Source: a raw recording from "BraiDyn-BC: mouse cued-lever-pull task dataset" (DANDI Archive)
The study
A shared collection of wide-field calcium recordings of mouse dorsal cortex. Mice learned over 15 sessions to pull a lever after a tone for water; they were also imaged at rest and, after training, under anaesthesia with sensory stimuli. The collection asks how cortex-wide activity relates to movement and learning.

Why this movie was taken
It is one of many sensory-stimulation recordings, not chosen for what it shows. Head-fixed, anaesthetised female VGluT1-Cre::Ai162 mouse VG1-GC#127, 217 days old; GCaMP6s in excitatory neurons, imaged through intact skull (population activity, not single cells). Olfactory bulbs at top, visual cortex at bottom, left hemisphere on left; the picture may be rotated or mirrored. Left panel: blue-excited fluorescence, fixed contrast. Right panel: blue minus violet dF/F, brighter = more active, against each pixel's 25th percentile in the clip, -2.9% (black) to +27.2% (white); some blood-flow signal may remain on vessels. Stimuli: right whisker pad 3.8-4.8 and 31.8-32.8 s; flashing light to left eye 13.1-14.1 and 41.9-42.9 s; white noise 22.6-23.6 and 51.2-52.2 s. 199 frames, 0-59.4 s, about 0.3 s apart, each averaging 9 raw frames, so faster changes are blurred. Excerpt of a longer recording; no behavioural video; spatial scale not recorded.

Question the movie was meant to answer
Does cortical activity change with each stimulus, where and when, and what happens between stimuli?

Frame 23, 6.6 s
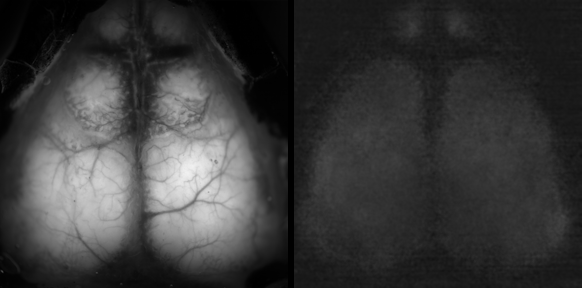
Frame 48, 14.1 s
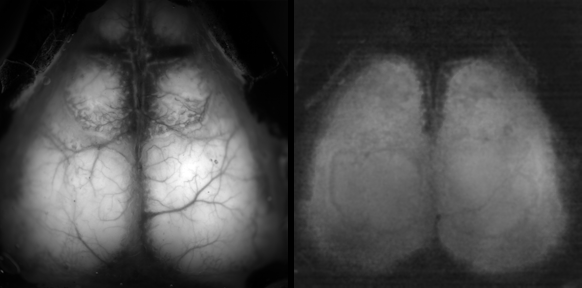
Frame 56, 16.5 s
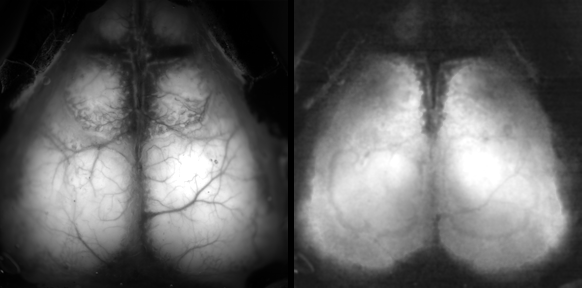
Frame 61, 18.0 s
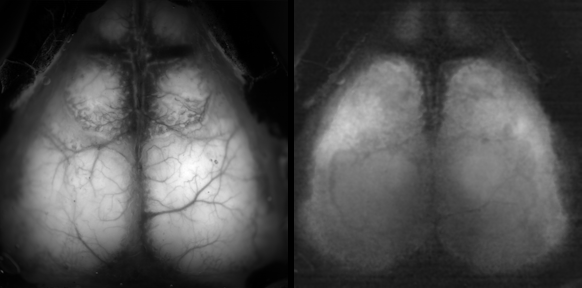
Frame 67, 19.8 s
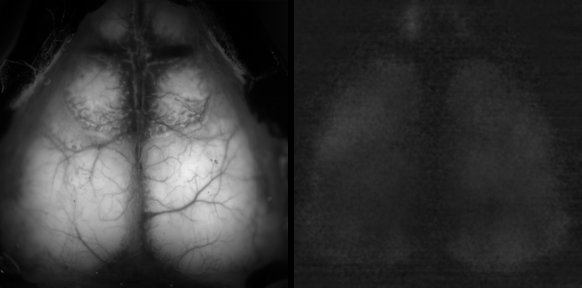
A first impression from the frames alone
Five of six stimuli are followed by a new bilateral wave: about 0.3-0.4 s after whisker onset, about 1.0-1.4 s after noise or second-light onset. Frames: waves start at 4.2 and 32.1 s (whisker), 24.0 and 52.2-52.5 s (noise) and 43.2 s (second light). The first light is the exception, because its wave is already starting at 12.9 s. About eleven waves occur in 59 s, so this many inside short post-stimulus windows looks more than casual, although I chose the windows after seeing the data. The noise and second-light waves do not begin in the matching sensory area; they start medially/parietally or laterally. Inference: whisker input may trigger an up state directly, while sound and light may trigger a non-specific one late, perhaps through thalamus or arousal systems, even without a visible primary response. Every stimulus lasts 1 s, so a delayed onset effect and an offset effect cannot be separated.

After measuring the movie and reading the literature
Touch, light and sound precede anaesthetised brain waves
In three anaesthetised mice, a touch, flash or noise was followed by a cortex-wide wave of activity sooner than chance predicts (15 of 17 stimuli), as already known for the anaesthetised slow-wave state.

First, what could not be tested: the full recordings, varied stimulus durations and an awake control were unavailable, so cause and route are inferred.

Under this anaesthetic the cortex alternates between quiet and large waves filling both hemispheres. The first reader noticed that five of six stimuli were soon followed by a new wave. That count stands: 5 of 6 within 1.8 s, excluding the coincident first light, against 1.8 expected (p = 0.013). At 1.5 s it is 4 of 6 (p = 0.015). Five of the eleven waves follow no stimulus, so waves also arise spontaneously. Mean latency to the next wave is 0.90 s, against 3.36 s when stimulus times are shifted (p = 0.005).

The reader chose windows after looking, so the two other anaesthetised mice are the fairer test. There 9 of 11 stimuli had a start 0.15-1.5 s after onset, against 4.1 expected (p = 0.007), and 8 of 9 when each clip's first stimulus is dropped (p = 0.003). Pooled at 1.8 s, it is 15 of 17 against 6.7. Single mice are weaker: 072 alone gives p = 0.06-0.11 by count. Averaging and excerpting could blur latency but not produce this locking, and uncorrected blue light shows the same starts.

Whisker stimuli act faster than light and noise (p = 0.018, 6 against 11 trials), but not significantly faster than light alone. The reader's 1.0-1.4 s delay for noise and light does not generalise: 0.4-1.7 s in the other mice. Four of seven such starts there precede stimulus offset, whereas all three in the main clip follow it, so an offset effect remains open here.

The light is probably not without a primary response. At 42.3 s right visual cortex, opposite the stimulated eye, brightens alone, the largest such asymmetry in a quiet stretch, although asymmetries this large occur in about a tenth of the clip's windows. In mouse 072 both light-associated rises begin there. Direct ignition from barrel cortex is not shown: left excess stood out in 1 of 6 whisker trials. Noise showed no early focus, but auditory cortex lies at the image edge.

The ordinary explanation fits best: sensory input can ignite a slow wave that the cortex also produces spontaneously. Wave size is inconclusive: post-stimulus rises are larger in 072 and no different in the other two mice. Schwalm et al. (PMC9722264) already report all-or-none stimulus-triggered waves, faster for touch than vision. Land et al. (PMC3504086) report auditory bursts and discuss the same routes. The source paper plots averaged maps but, in the passages read, no wave timing. Little beyond the drug mixture and modality set is left as new.

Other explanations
1. Chance with rhythmic spontaneous waves. Against: pooled 15 of 17 against 6.7 expected. For: noise alone in this clip p = 0.17; held-out light p = 0.15 (2 of 3 within 1.5 s, 1.35 expected); single-mouse counts sometimes p > 0.05. About 3% for the whole effect; about 30% for any one noise wave in this clip.
2. Stimulus-offset effect for noise and light. For: all three non-coincident main-clip cases start 0.3-0.7 s after offset by detector (0.0-0.4 s by first rise), and 3 of 7 in the other mice start after offset. Against: 4 of 7 in the other mice start before offset (0.4, 0.5, 0.6, 0.9 s). About 10% as the general account; open for the main clip.
3. Non-specific arousal or thalamic ignition. For: noise waves start bilaterally, medially or parietally. Against, for light: right V1 starts in 072. About 35% for noise; untested.
4. Measurement artefact (blood flow, LED leak, averaging). Against: uncorrected blue agrees; anatomical patterns. About 1%.
5. Stimulus simply adds an evoked response to ongoing activity. For: in mouse 072 post-stimulus rises are larger than spontaneous (median 10.0 against 7.8%, p = 0.035). Against: no difference in main (11.3 against 12.3, p = 0.52) or 030 (9.3 against 12.9, p = 0.25). About 10%.
6. Refractoriness sets latency. No relation found (Spearman 0.10, p = 0.71, n = 17), which does not support the published refractory effect, but is underpowered.

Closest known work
Nearest, opened by passages: PMC9722264 (Schwalm et al. 2022). Same: wide-field calcium imaging in mice in a slow-wave state; stimuli trigger propagating, often all-or-none waves (forepaw: mean probability 90%); somatosensory faster than visual; direction depends on modality. Different: isoflurane slow-wave state (medetomidine alone gave the persistent state); no deliberate auditory series in the passages read; a 2 s refractory period, not seen here.

PMC3504086 (Land et al. 2012; opened by passages). Same: visual and auditory stimuli trigger bursts like spontaneous ones under deep anaesthesia; late non-specific auditory bursts in V1; cortical spread against unspecific thalamic/midbrain ascent already discussed. They state that the late visual component is not coupled to stimulus offset. Different: isoflurane, electrodes in V1 and subiculum, 56-200 ms latencies.

PMC7835516 (not opened; abstract): focal, shifting starts and rapid spread under isoflurane in rats.

Kuroki et al. 2018 (not opened; title only, reference 32 of the source): multisensory integration of slow waves in association cortex, cited for this anaesthetic.

Left as new: the drug mixture and three modalities in this dataset, a new setting at most; Kuroki may already cover it.

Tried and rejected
WENT AGAINST THE READING: windows shorter than 1 s lose the main-clip effect (p = 0.06-0.11); main clip without its first stimulus p = 0.06 at 1.5 s; 072 by strict count p = 0.06-0.11; one detector setting in 030 p = 0.26; held-out light alone p = 0.15; barrel asymmetry unremarkable in 5 of 6 whisker trials; V1 asymmetry also high (z = 3.7) after a whisker stimulus in 030; no latency-recovery relation. Mouse 072's first whisker wave begins in the frame containing onset (latency 0.1 s), so it may not be triggered; the strict counts exclude it.

WITHDRAWN: an earlier draft said post-stimulus waves are no larger than spontaneous ones; in 072 they are larger (p = 0.035).

NOT RUN: the full 15 min recordings and the other mice of the dataset (not supplied); varied stimulus duration; an awake control; a dedicated auditory region.

PROCESSING: subtraction did not create the starts (blue-only check). Averaging 9 frames blurs latency by up to 0.3 s but cannot lock starts to stimuli. Excerpts begin 3.8-3.9 s before a stimulus, so first stimuli were dropped as a check and the pooled result held (11 of 14, 4.5 expected, p = 0.0006). The three clips were supplied, not sampled by me.

